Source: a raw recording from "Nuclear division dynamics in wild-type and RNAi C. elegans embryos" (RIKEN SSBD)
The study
A collection of 3D time-lapse recordings of early C. elegans embryos, either wild type or with one gene silenced by RNAi, made to measure nuclear division dynamics.

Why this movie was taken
It is one of the wild-type (N2) recordings, with no gene silenced. Imaging is label-free differential interference contrast (DIC): there is no fluorescent marker, and grey levels reflect optical relief, not the amount of any molecule. The six panels are six focal planes of the same embryo, 3.5 µm apart, in reading order (left to right, top row then bottom), so a nucleus can pass from one panel to the next; they are not six embryos. Scale is given as 0.158 µm per pixel. There are 180 frames, 40 s apart, from 0 to 119.3 min of recording. Time since fertilisation is not recorded and anterior is not marked. Each frame was shrunk and divided by its median brightness, so overall brightness changes between frames cannot be interpreted. 21 frames are missing from this copy and appear black; this is not biological. Material between the planes may be missed. The recording was not chosen for what it shows and may be uneventful.

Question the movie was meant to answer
When and where do nuclei divide in an early wild-type embryo, and how do they move?

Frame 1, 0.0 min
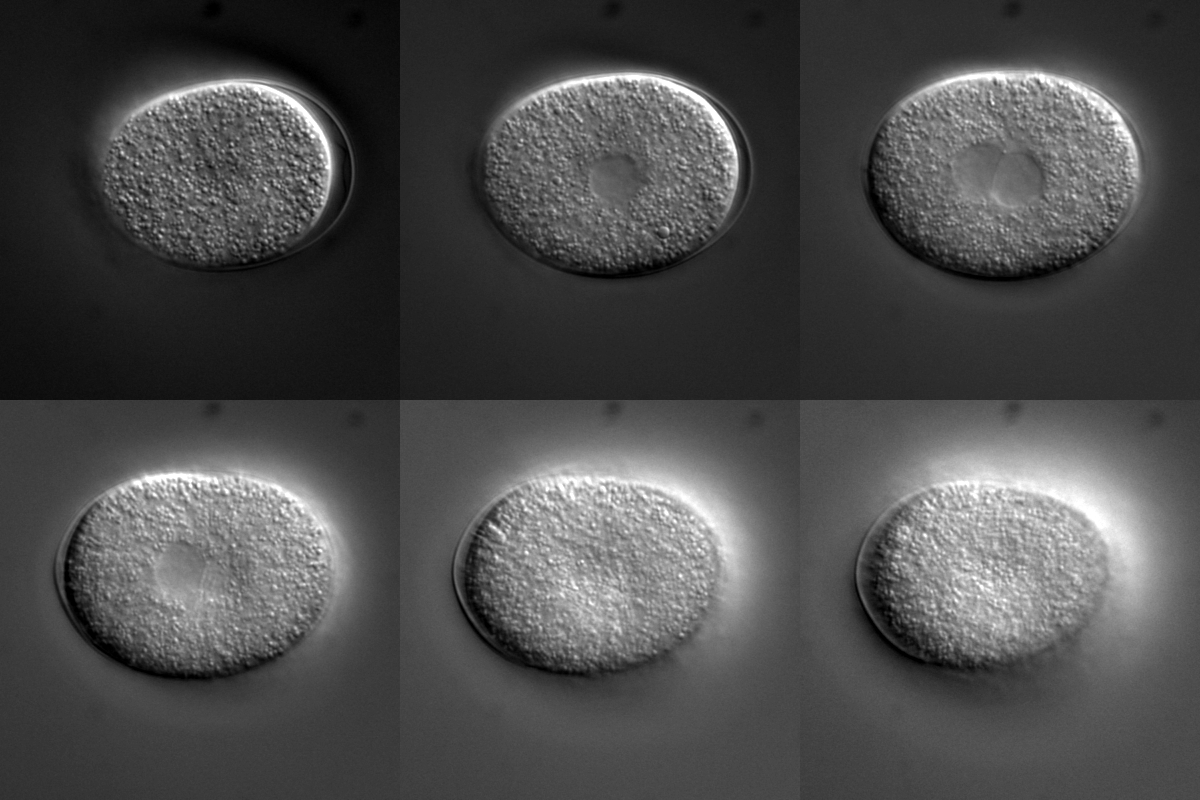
The embryo is a single fertilised cell, the zygote (P0), in its eggshell, with the maternal and paternal pronuclei already met but not yet in mitosis. The two smooth discs pressed together near the cell's middle are these pronuclei, which exclude the yolk granules and organelles that roughen the cytoplasm. They share the third plane, while one appears alone in the second and the other in the fourth, so the pair is tilted in depth. Both envelopes still look intact, the outline is smooth without a pseudocleavage furrow, and no spindle is visible, so this is probably prophase.

In other work, the sperm brings the centrosomes and marks the future posterior, where PAR proteins polarise the cortex. Microtubules and dynein draw the pronuclei together, then centre and rotate the pair with its centrosomes, so that the spindle forms along the long axis. Cortical pulling then shifts the spindle posteriorly, giving a larger AB and a smaller P1. The pair's central position suggests centring is largely done, but the centrosomes are not clear enough to judge rotation, and neither pole can yet be called anterior.

With no gene silenced, the recording will follow the normal timing, place and movement of nuclear divisions from this first one onward.

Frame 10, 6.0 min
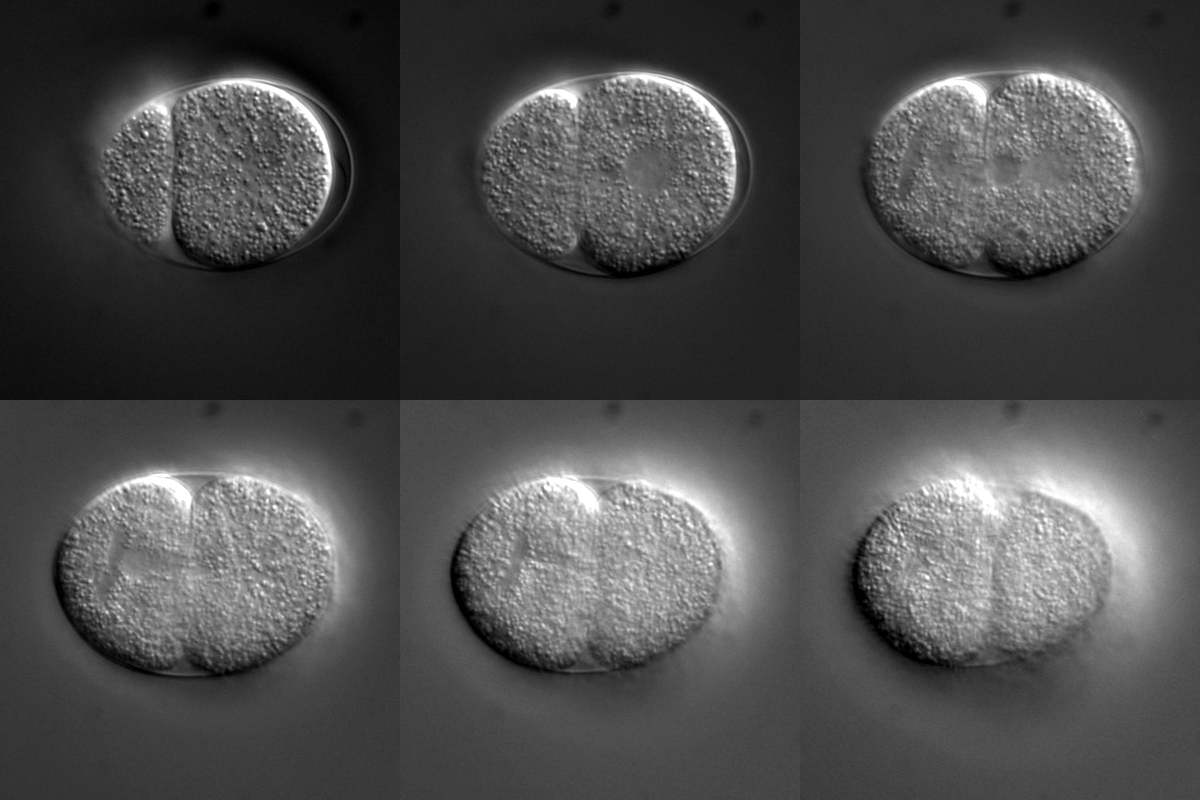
P0 has gone through its first mitosis and split unequally, so two cells now fill the eggshell. The pronuclear outlines faded by about 2 min, consistent with envelope breakdown, which supports the earlier call of prophase. By 4 min a yolk-free spindle region lay along the long axis, and by 5.3 min a deep furrow had cut between its ends, so ingression was fast. The boundary now crosses the embryo, though the midbody and final sealing cannot be resolved.

The larger cell is probably AB and the smaller P1, which sets a provisional anterior end. P1 contains a flattened, plate-like clear zone across the axis, while AB's is rounder; in other work, stronger posterior cortical pulling flattens the posterior centrosome like this. Such pulling by dynein, with the spindle displaced, probably set the off-centre furrow that an actomyosin ring then closed. Small clear patches beside the boundary may be re-forming nuclei, suggesting telophase.

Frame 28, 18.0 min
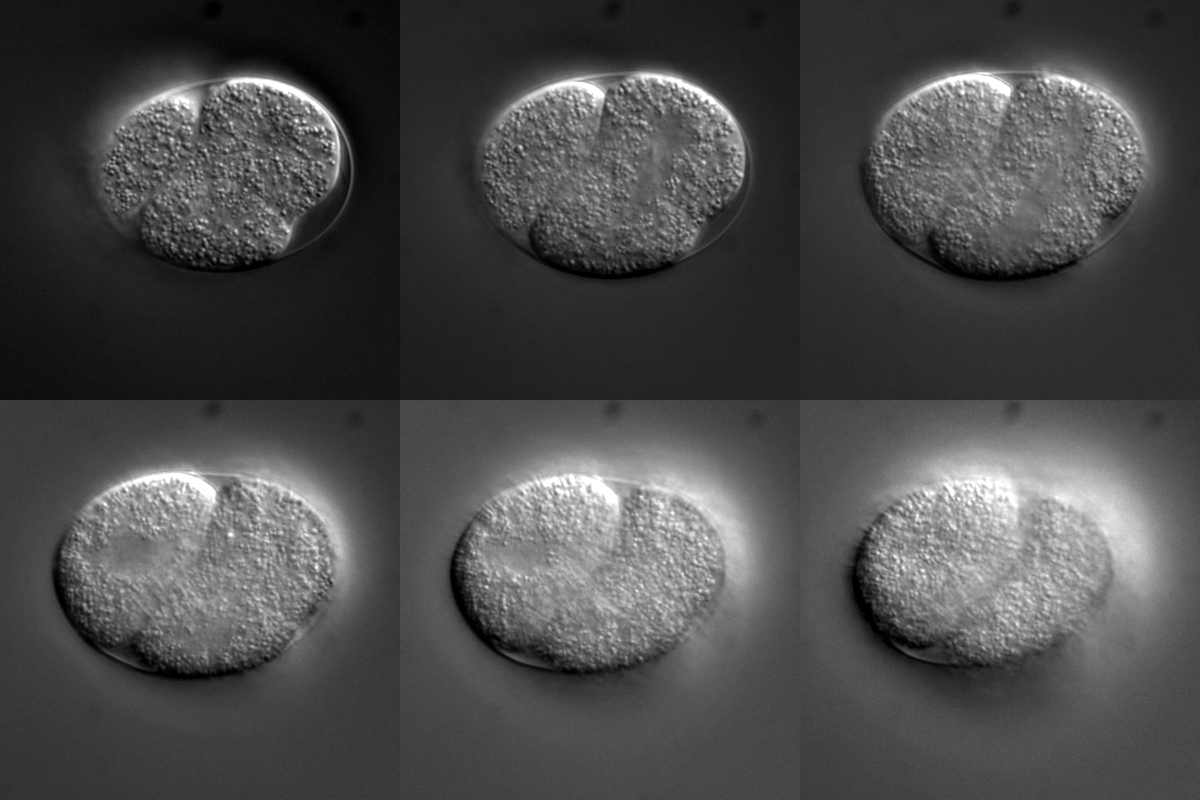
The two cells have passed through interphase, and AB is now dividing ahead of P1, which supports the earlier AB/P1 call. The small clear patches beside the boundary did become nuclei. They swelled by 10 to 14 min, AB's settling centrally and P1's lying toward the posterior before shifting inward. AB's smooth nuclear disc lost its outline by 16 min, while P1's remained. In other work, AB's larger size and lower checkpoint activity, with unequal cell-cycle regulators such as PLK-1, make it enter mitosis about two minutes earlier.

Within the last two minutes AB elongated obliquely across the long axis, and a furrow now notches its anterior side, strongest in the upper planes, so cytokinesis is incomplete. Confined by the eggshell, one end of AB has pushed back alongside P1; this is probably future ABp, making that side provisionally dorsal. P1 has no furrow, and its clear area has lost its sharp edge, suggesting early mitosis.

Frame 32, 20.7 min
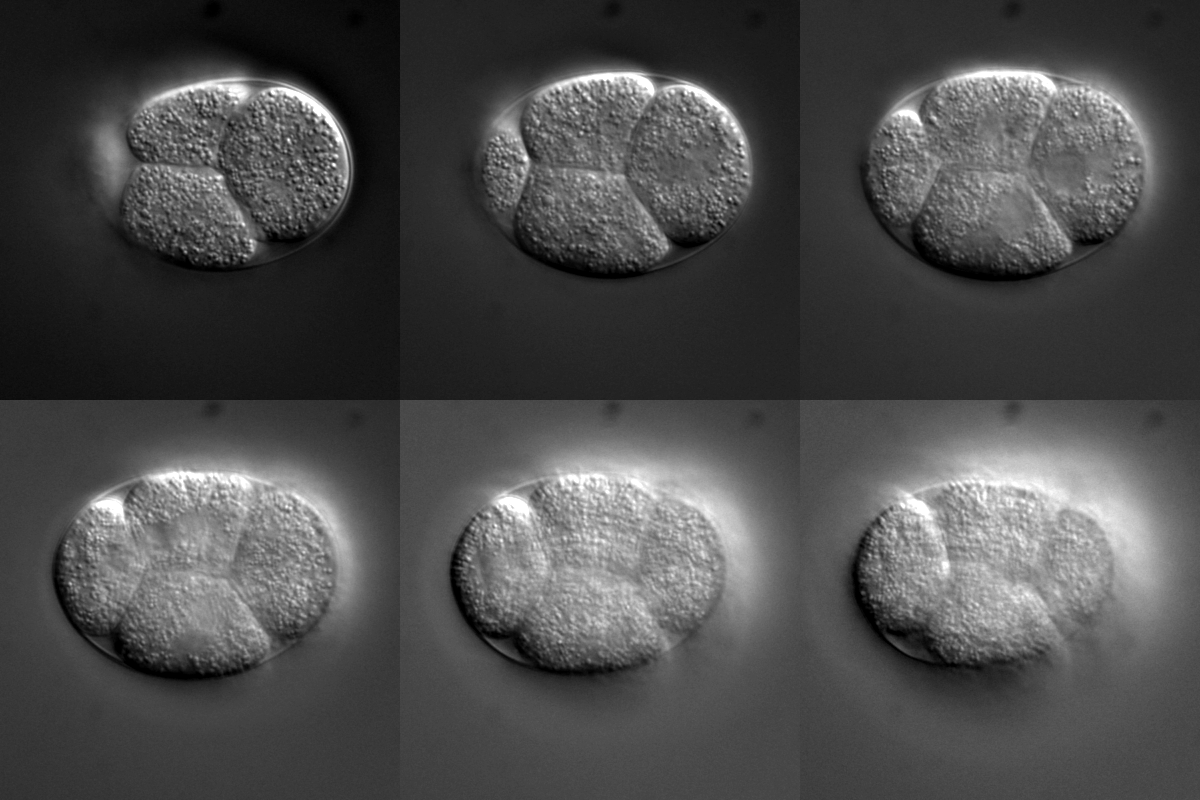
AB and P1 have both finished dividing, giving the four-cell embryo in its rhombus arrangement. AB's furrow deepened first, and by 19.3 min a boundary ran across the cell in the upper planes, separating ABa at the anterior end from ABp. P1 still had no furrow then, only an elongated clear zone along the long axis, probably its spindle. By 20.7 min it had split into EMS, opposite ABp, and P2 at the posterior end. P1's furrow therefore formed and crossed within about 1.4 min, roughly two minutes after AB's, consistent with the expected lag.

P2 sits deeper than EMS, being absent from the top plane and large in the lower ones, so P1's division was tilted in depth. This layout supports calling ABp's side dorsal. ABp and EMS border P2 while ABa does not; in other work, P2 signals to ABp through Notch and to EMS through Wnt. Clear areas in the daughters probably include re-forming nuclei.

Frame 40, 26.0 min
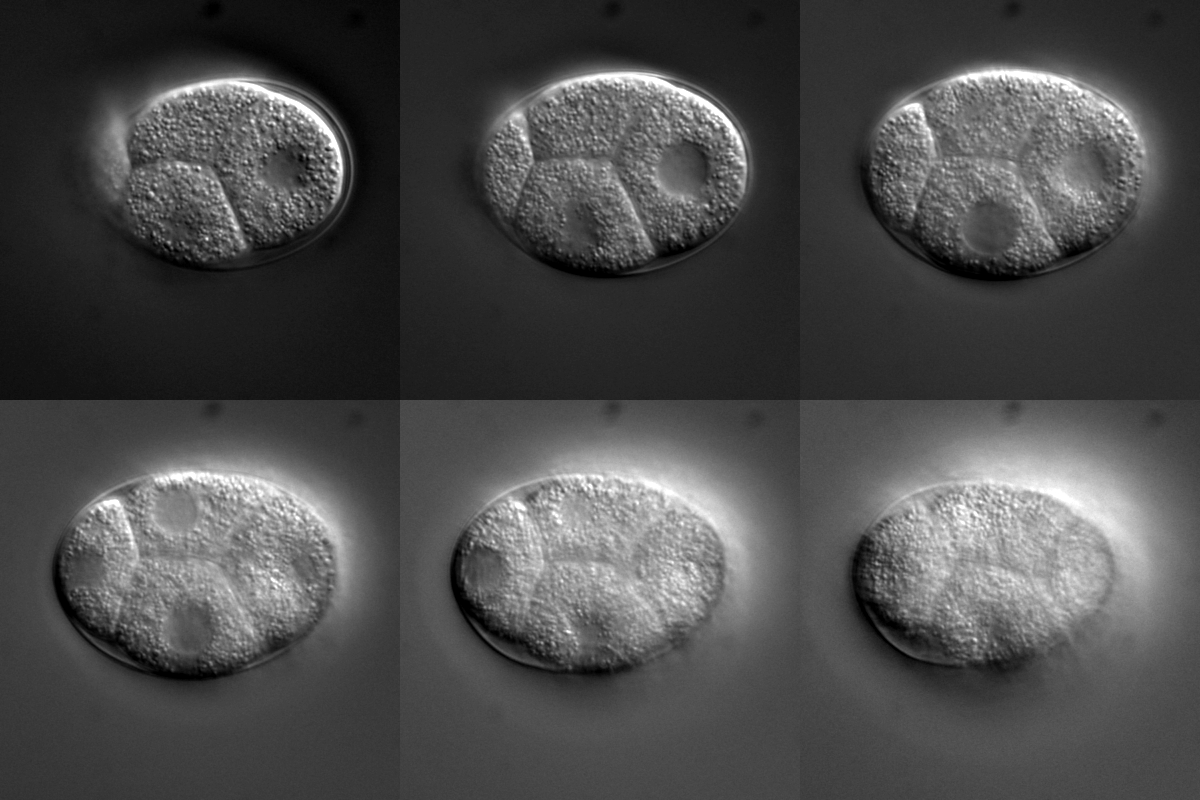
All four cells have rebuilt their nuclei and are in interphase, confirming that the clear areas seen earlier included forming nuclei. Discs with recognisable edges were present by 22.7 min, and those of ABa and ABp swelled until 26.0 min. The EMS and P2 nuclei remain smaller, which fits their later birth and smaller parent cell, although planes may cut nuclei off-centre. Growth probably reflects import through new nuclear pores and chromatin decondensation; in other embryos, DNA replication follows almost without gap phases.

The nuclei also move: ABa's now extends into the top plane, and ABp's shifts from the fourth plane into the third. EMS's stays near the P2 side, as expected for a recent sister. Centrosomes and microtubules probably drive these shifts.

The cells meanwhile flatten together, filling the notches between them. P2's convex border with EMS straightened mainly between 24.0 and 25.3 min, probably as cortical tension eased after mitosis and adhesion spread the contacts. No cell has entered another visible division.

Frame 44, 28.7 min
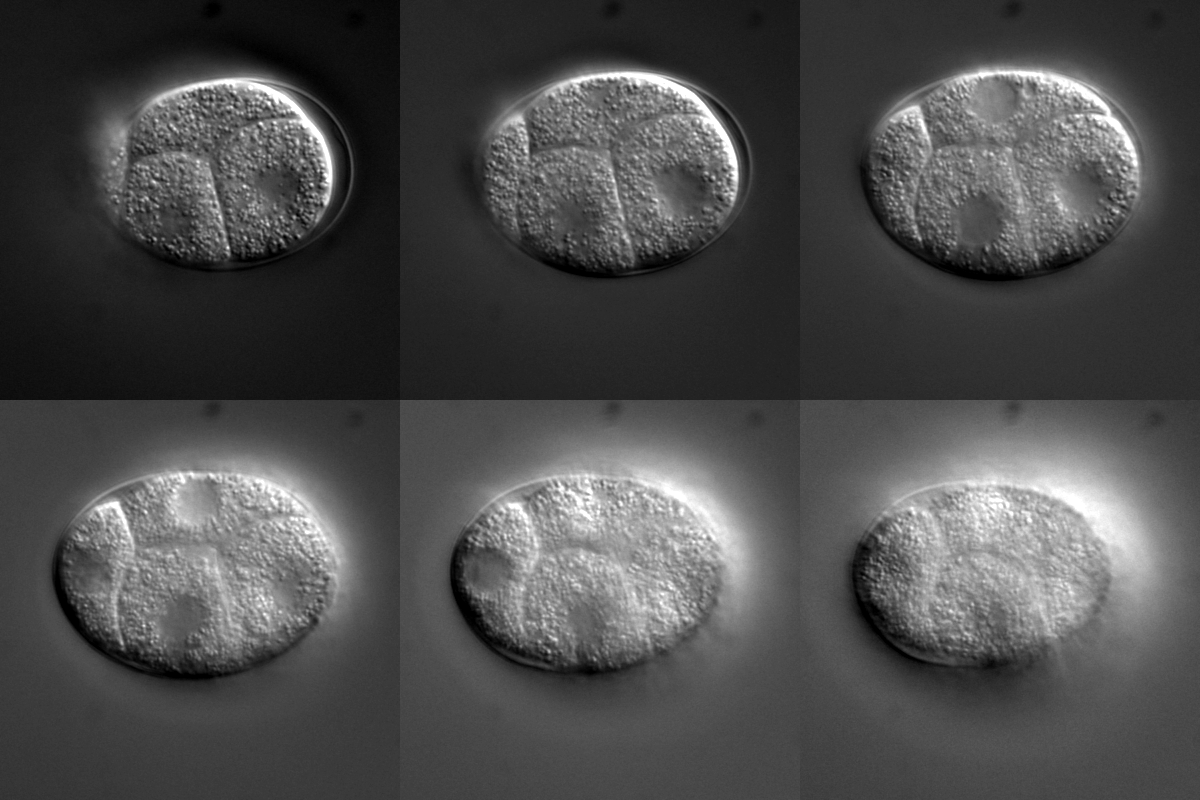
ABa and ABp are probably entering mitosis together, ahead of EMS and P2. Both AB nuclei keep recognisable edges at 27.3 min, but ABp's outline softens by 28.0 min and ABa's by 28.7 min, leaving smaller, diffuse clear areas into which granules encroach. This fits the start of envelope breakdown, although a shift in depth could blur them too. In other work, sister AB cells inherit similar cell-cycle regulators and divide nearly synchronously. Neither yet shows a clear spindle or furrow.

ABa also rounds up, gaining a convex border with EMS in the upper planes from 27.3 min and drawing back from the anterior eggshell. The ABa–ABp contact, oblique before, swings nearly perpendicular to the long axis, probably as mitotic cortical tension rises.

EMS and P2 still hold distinct nuclei. EMS's moves away from P2 toward its cell centre and enters the third plane, probably centred by microtubules and dynein before spindle assembly.

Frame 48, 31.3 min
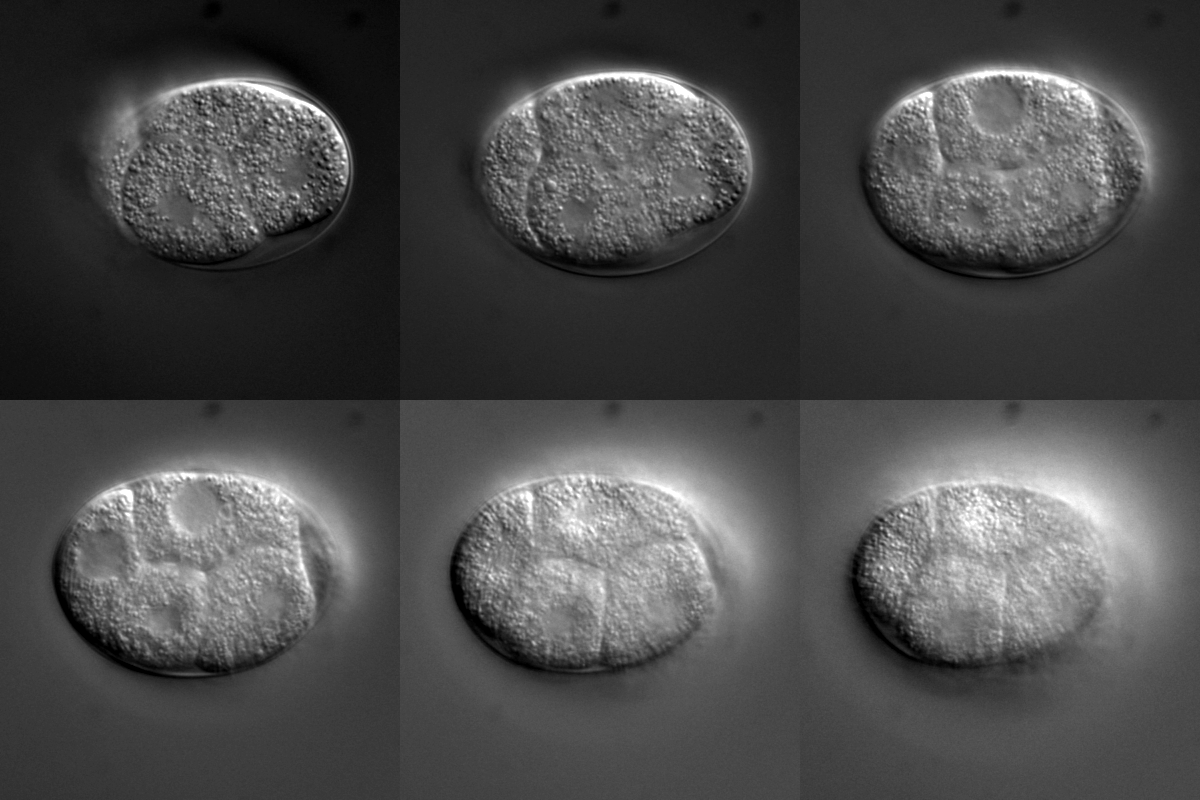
ABa and ABp are probably dividing together across the left–right axis, skewing as they do so, while EMS and P2 still have intact nuclei. The small clear areas that replaced the AB nuclei by 30.0 min now span most planes, consistent with spindles tilted into depth. Furrows facing the viewer would be hard to see, so anaphase or early cytokinesis is an inference.

The skew is fast, mostly within 30.0–31.3 min. ABa's upper part reaches the anterior eggshell while its lower part pulls back, leaving a gap in the fourth plane. The ABa–ABp border shifts anteriorly in the top plane and posteriorly in the deepest, and blurs between, probably because the membrane now lies oblique, not because the cells fused.

In other embryos, chiral actomyosin flows drive this skew, moving left daughters anteriorly and setting the body's left–right handedness. If the top plane is nearest the viewer, it is the left side, and this direction fits. P2's nucleus meanwhile rises from the fifth plane into the fourth.

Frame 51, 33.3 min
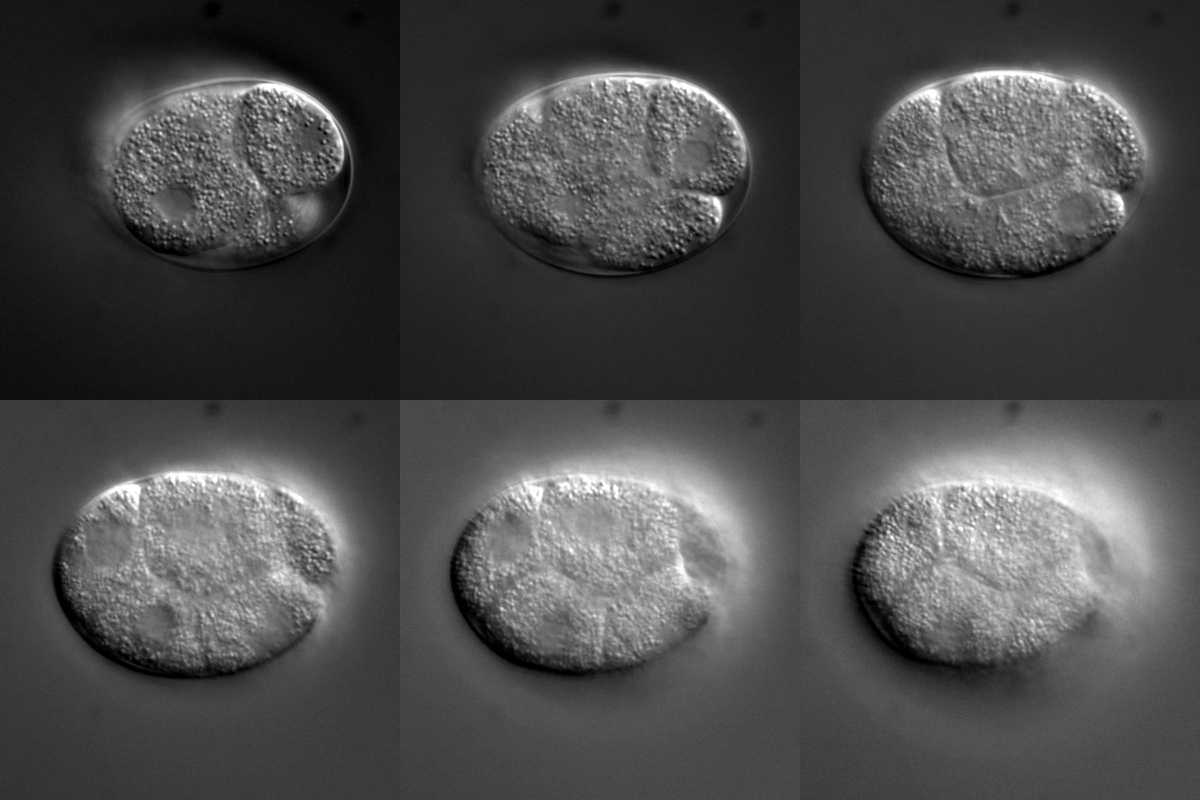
ABa and ABp have each produced two nucleated daughters, confirming the inferred anaphase, so the embryo is reaching six cells. At the anterior end, a furrow visible by 32.7 min cuts between provisional ABal in the upper planes and deeper, more dorsal ABar. Smooth nuclear discs return in both, and also in ABpl (top plane) and ABpr (fourth plane), consistent with telophase envelope reassembly. The ABpl–ABpr membrane is unresolved, probably because it lies nearly parallel to the focal planes.

EMS is now entering mitosis: its crisp nuclear edge fades from 32.0 min, leaving a broad, diffuse clear area that lengthens along the long axis by 33.3 min, probably a forming spindle. In other work, P2's Wnt and Src signals align this spindle so that EMS yields MS and E. EMS also rounds, bulging against the AB daughters and opening a ventral notch beside P2, probably from rising mitotic cortical tension. P2 still shows a nuclear area but no furrow, so it lags EMS.

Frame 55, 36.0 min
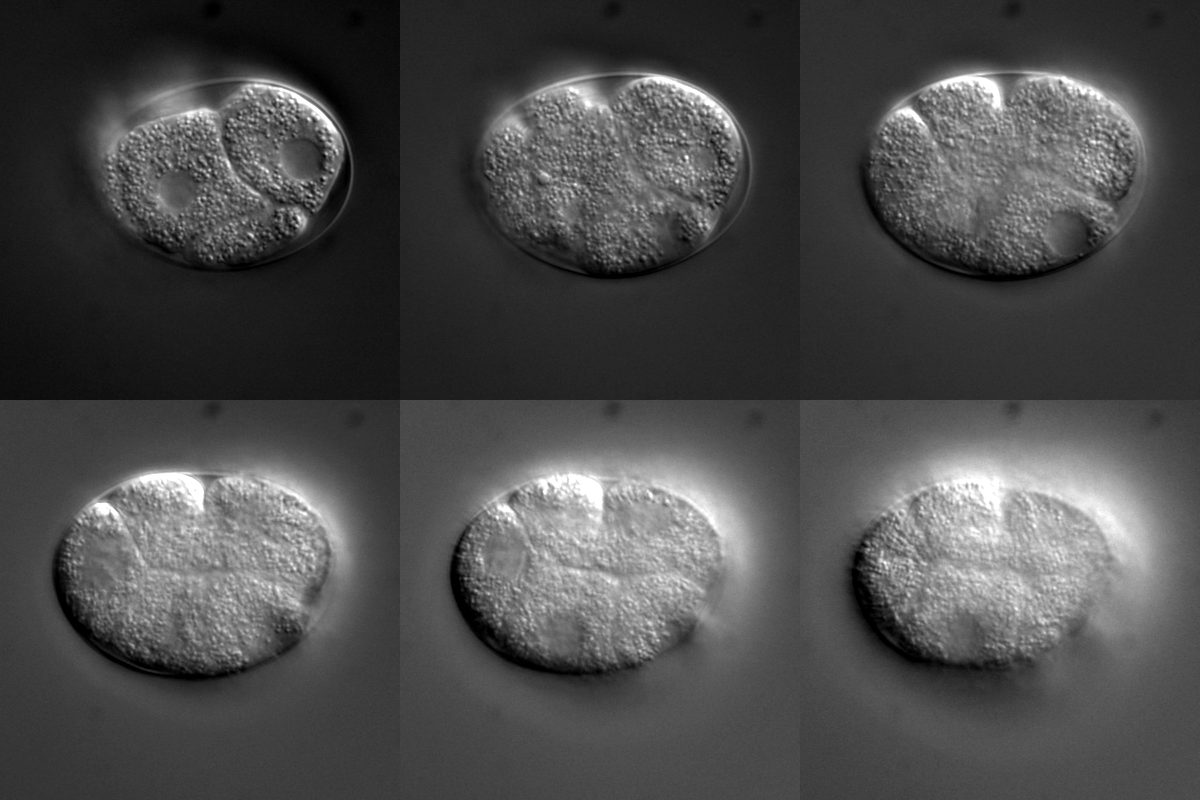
EMS is now cleaving across the long axis, which confirms the forming spindle inferred earlier. Its clear spindle region stays elongated through 34.7 min. A ventral dent then becomes a notch by 35.3 min and a deep furrow by 36.0 min, visible in the second to sixth planes. It separates provisional MS, toward the anterior, from E beside P2, although complete closure cannot be confirmed. An actomyosin ring positioned by the anaphase spindle probably drives this fast ingression.

The AB daughters are in interphase: nuclear discs enlarge and sharpen in ABal and ABar, and ABal's rises into the top plane, probably through nuclear import and centrosome-guided movement. ABal and ABar also close the open gap between them, probably as their cortices relax and adhesion spreads.

P2 still has a nucleus but no furrow. Its edge softens by 36.0 min, perhaps marking approaching mitosis, though a depth shift could do the same. The order AB daughters, then EMS, then P2 fits the slower germline cycle known from other embryos.

